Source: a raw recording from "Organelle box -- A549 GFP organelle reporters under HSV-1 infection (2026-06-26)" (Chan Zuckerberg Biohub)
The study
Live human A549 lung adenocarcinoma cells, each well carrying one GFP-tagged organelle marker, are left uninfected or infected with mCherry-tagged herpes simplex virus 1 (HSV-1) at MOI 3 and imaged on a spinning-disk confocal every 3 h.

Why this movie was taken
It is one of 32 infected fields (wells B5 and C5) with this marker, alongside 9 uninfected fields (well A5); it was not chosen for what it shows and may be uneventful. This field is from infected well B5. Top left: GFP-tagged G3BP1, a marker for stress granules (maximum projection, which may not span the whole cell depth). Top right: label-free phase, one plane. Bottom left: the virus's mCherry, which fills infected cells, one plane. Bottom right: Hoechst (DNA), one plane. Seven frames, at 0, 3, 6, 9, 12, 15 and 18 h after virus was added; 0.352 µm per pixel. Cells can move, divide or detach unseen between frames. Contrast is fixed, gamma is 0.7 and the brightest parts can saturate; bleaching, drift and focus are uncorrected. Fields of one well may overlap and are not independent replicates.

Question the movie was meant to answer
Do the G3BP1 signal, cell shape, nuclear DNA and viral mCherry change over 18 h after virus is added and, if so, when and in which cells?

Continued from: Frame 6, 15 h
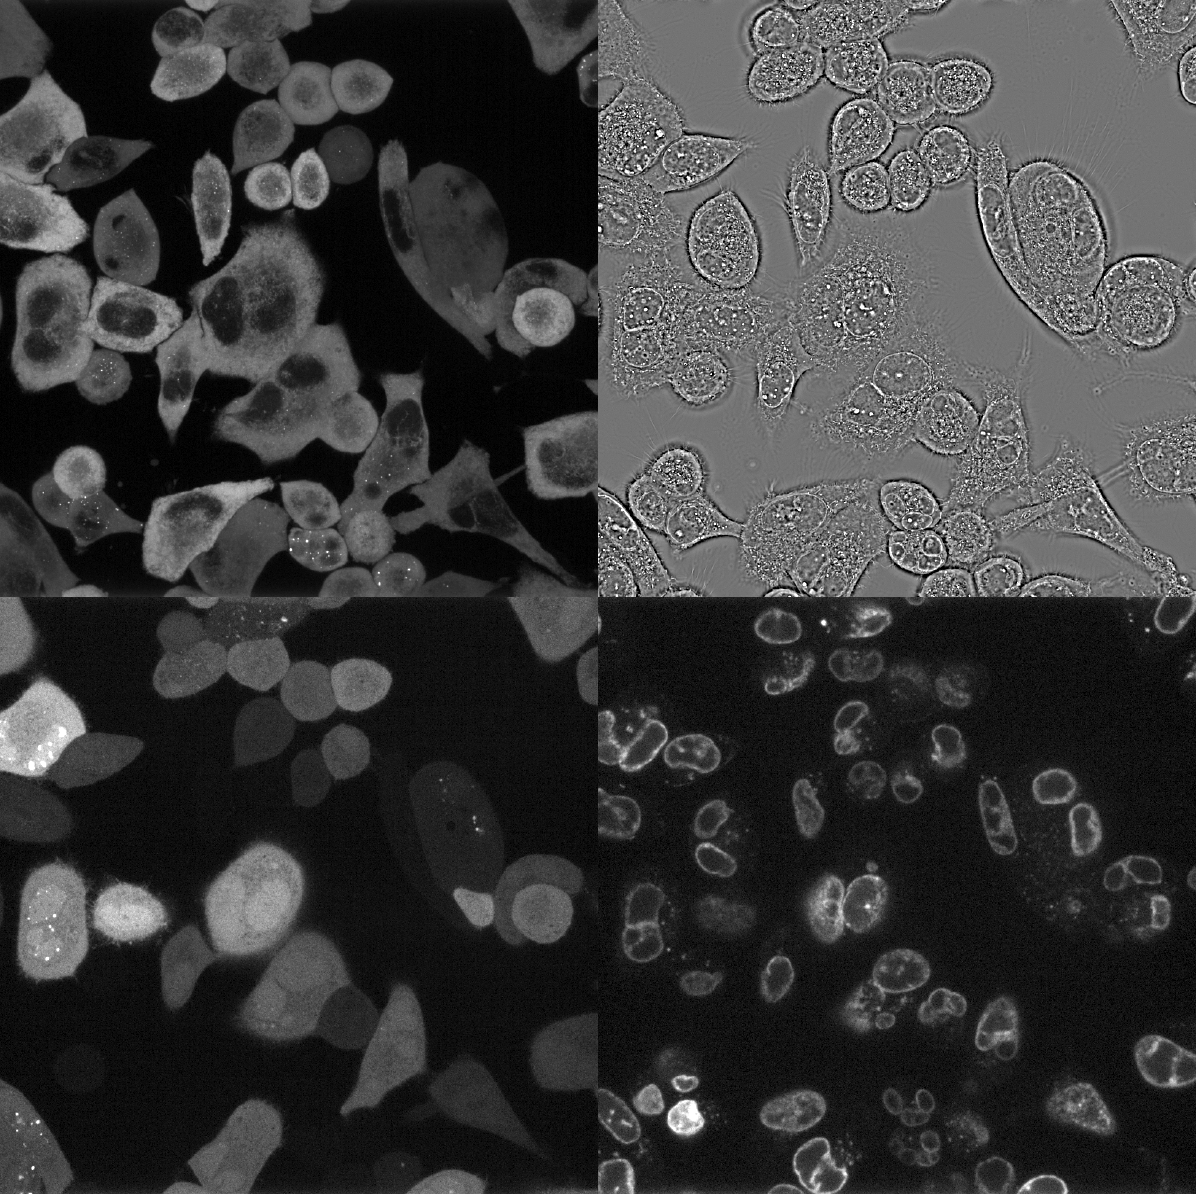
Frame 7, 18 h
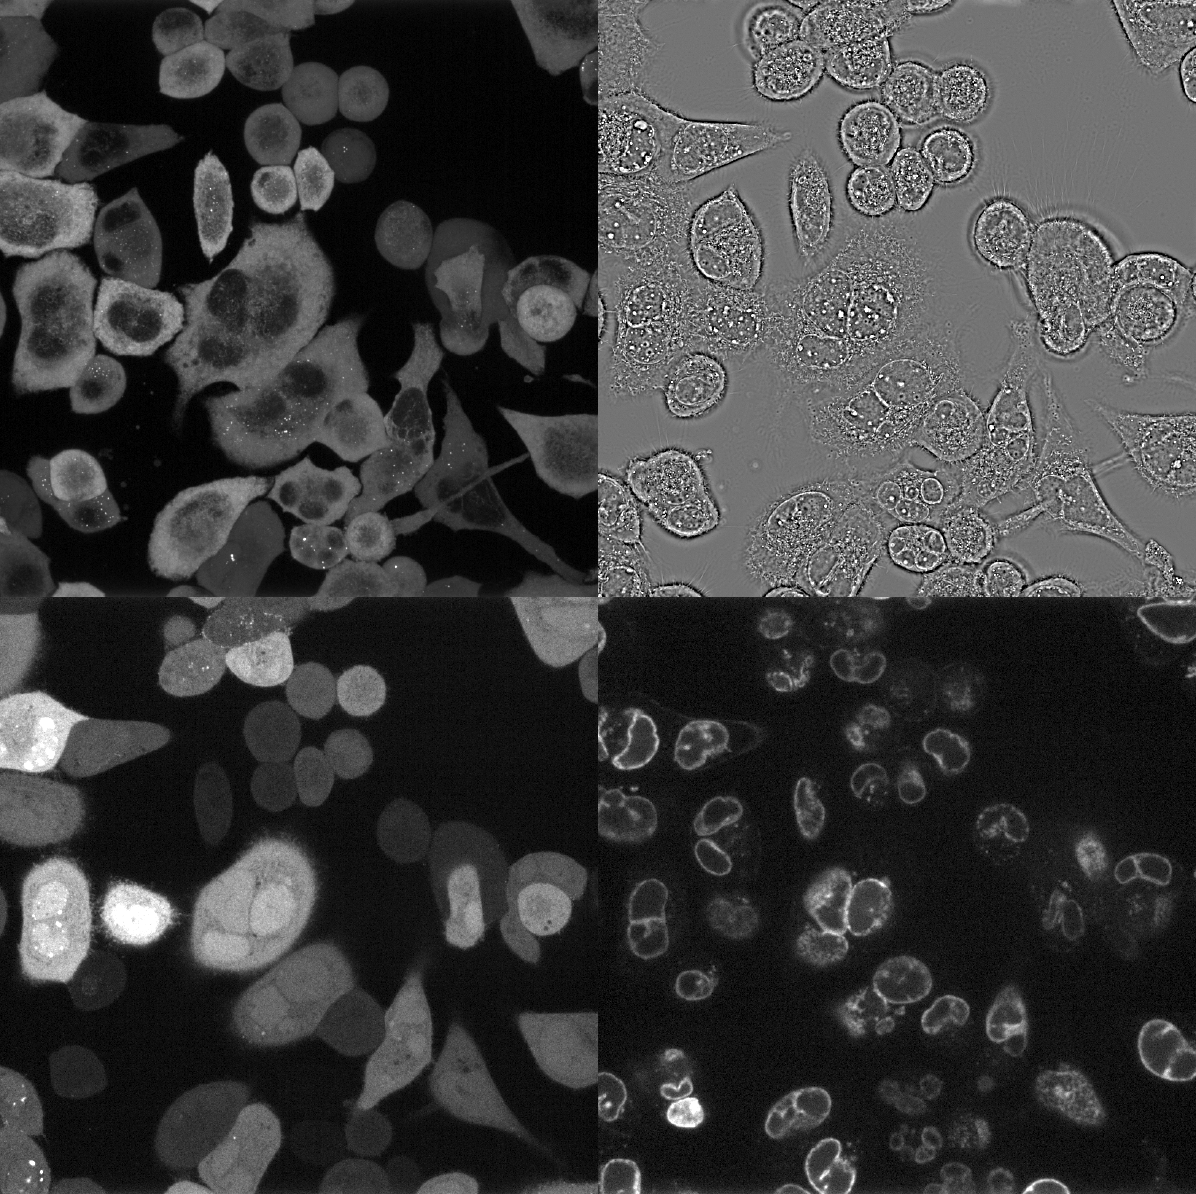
Cell fusion now looks convincing. The slender mCherry-positive cell beside the central one no longer has a separate outline, and the shared cytoplasm contains three nuclei instead of two, probably joined by viral glycoproteins.

Viral expression continues to rise. Nearly all cells show at least dim mCherry, and one upper rounded cell brightens sharply. Most cells that bore granules at 9 h have now become positive, including the re-spread upper cell, which still holds foci, and the small cell below the left fused pair. Granules therefore marked cells with late reporter expression more than cells that stayed free of it, whether they were infected early and delayed or infected later. The lower-left cell with compact DNA remains negative, as does the merged pair at left, even though both of that pair's nuclei have rimmed DNA. The large bottom cell turns positive, and its nucleus, evenly stained at 15 h, is now hollowed.

Bright new G3BP1 foci appear in the mCherry-positive binucleate cell just below the fused one: other cells lose foci, but viral expression does not prevent granules. The cause could be late double-stranded RNA sensing or another stress.

The slender cell beside the giant has rounded up and the giant has retracted, while a small multilobed, mCherry-negative cell has spread, so shape does not simply track reporter level.

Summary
HSV-1 expresses its genes in the nucleus, while host cells can answer by stalling translation and condensing G3BP1 into stress granules. At 0–3 h, G3BP1 was mostly dispersed and mCherry undetectable. By 6 h, about eight cells had formed granules and retraction had opened gaps, while the first faint mCherry appeared in a different cell. At 9 h, about fourteen cells were positive, mostly without granules; three neighbouring pairs appeared to have fused, and the leading nucleus had DNA pushed to its rim, probably by replication compartments. At 12 h more than thirty cells were positive, and by 18 h nearly all. Many granules faded, but new ones formed in positive cells at 12 and 18 h, and most earlier granule cells eventually turned positive. By 15 h mCherry was brighter in the nuclei than the cytoplasm of fused cells; by 18 h the central cell shared one cytoplasm among three nuclei. Onset was markedly asynchronous, perhaps reflecting differences in viral dose, cell state or secondary infection; even at MOI 5, onset elsewhere varied by more than 3 h (PMC5671993).

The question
Largely yes: all four readouts change. G3BP1 condenses in a minority by 6 h, mostly in mCherry-negative cells; the separation is clearest at 9 h and breaks down from 12 h. Typical cytoplasmic G3BP1 signal also falls by about 30% over 18 h, against little change in two uninfected fields, but is not lowest where mCherry is brightest. Cell cover falls from 78% at 3 h to about 50% by 12 h, including through rounding of negative cells, while uninfected fields fill in; some cells re-spread. DNA begins to weigh toward the rim in a few nuclei at 6 h and does so in about half of measurable nuclei from 12 h, mostly but not only positive ones; uninfected nuclei hardly do. mCherry is barely detectable at 6 h and nearly universal by 18 h. Causes remain unresolved: reporter-negative cells may be infected, and 3 h gaps, focus and overlap limit tracking.

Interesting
1. Early granules and mCherry mostly occupy different cells, yet most granule cells later express mCherry, so granules accompany delay rather than escape. Granules were not seen with wild-type HSV-1 strains F and KOS, but form late with vhs-defective virus (PMC4810271). Host arrest may slow the virus, or granule cells may be infected later. Track cells every 15 minutes, stain ICP4 and phospho-eIF2α, and compare PKR- and G3BP1/2-knockout cells.

2. Neighbours merge into multinucleate cells from 9 h. Single changes in gB, gK or gD can make HSV-1 syncytial (PMC12499918), so this strain may carry one, or A549 cells may be permissive. Fusion is likely for the central cell. Mix cells with two cytoplasmic dyes, block gB or gD, and sequence gB, gK and gD.

3. Near the right edge, a round cell touches a binucleate neighbour at 9 h, overlaps it at 12 h and sits within its crescent at 15 and 18 h. This resembles cell-in-cell engulfment, which might move virus between cells, but stacking could look the same, so confidence is low. Membrane-labelled z-stacks, uninfected controls and ROCK inhibition would test it.

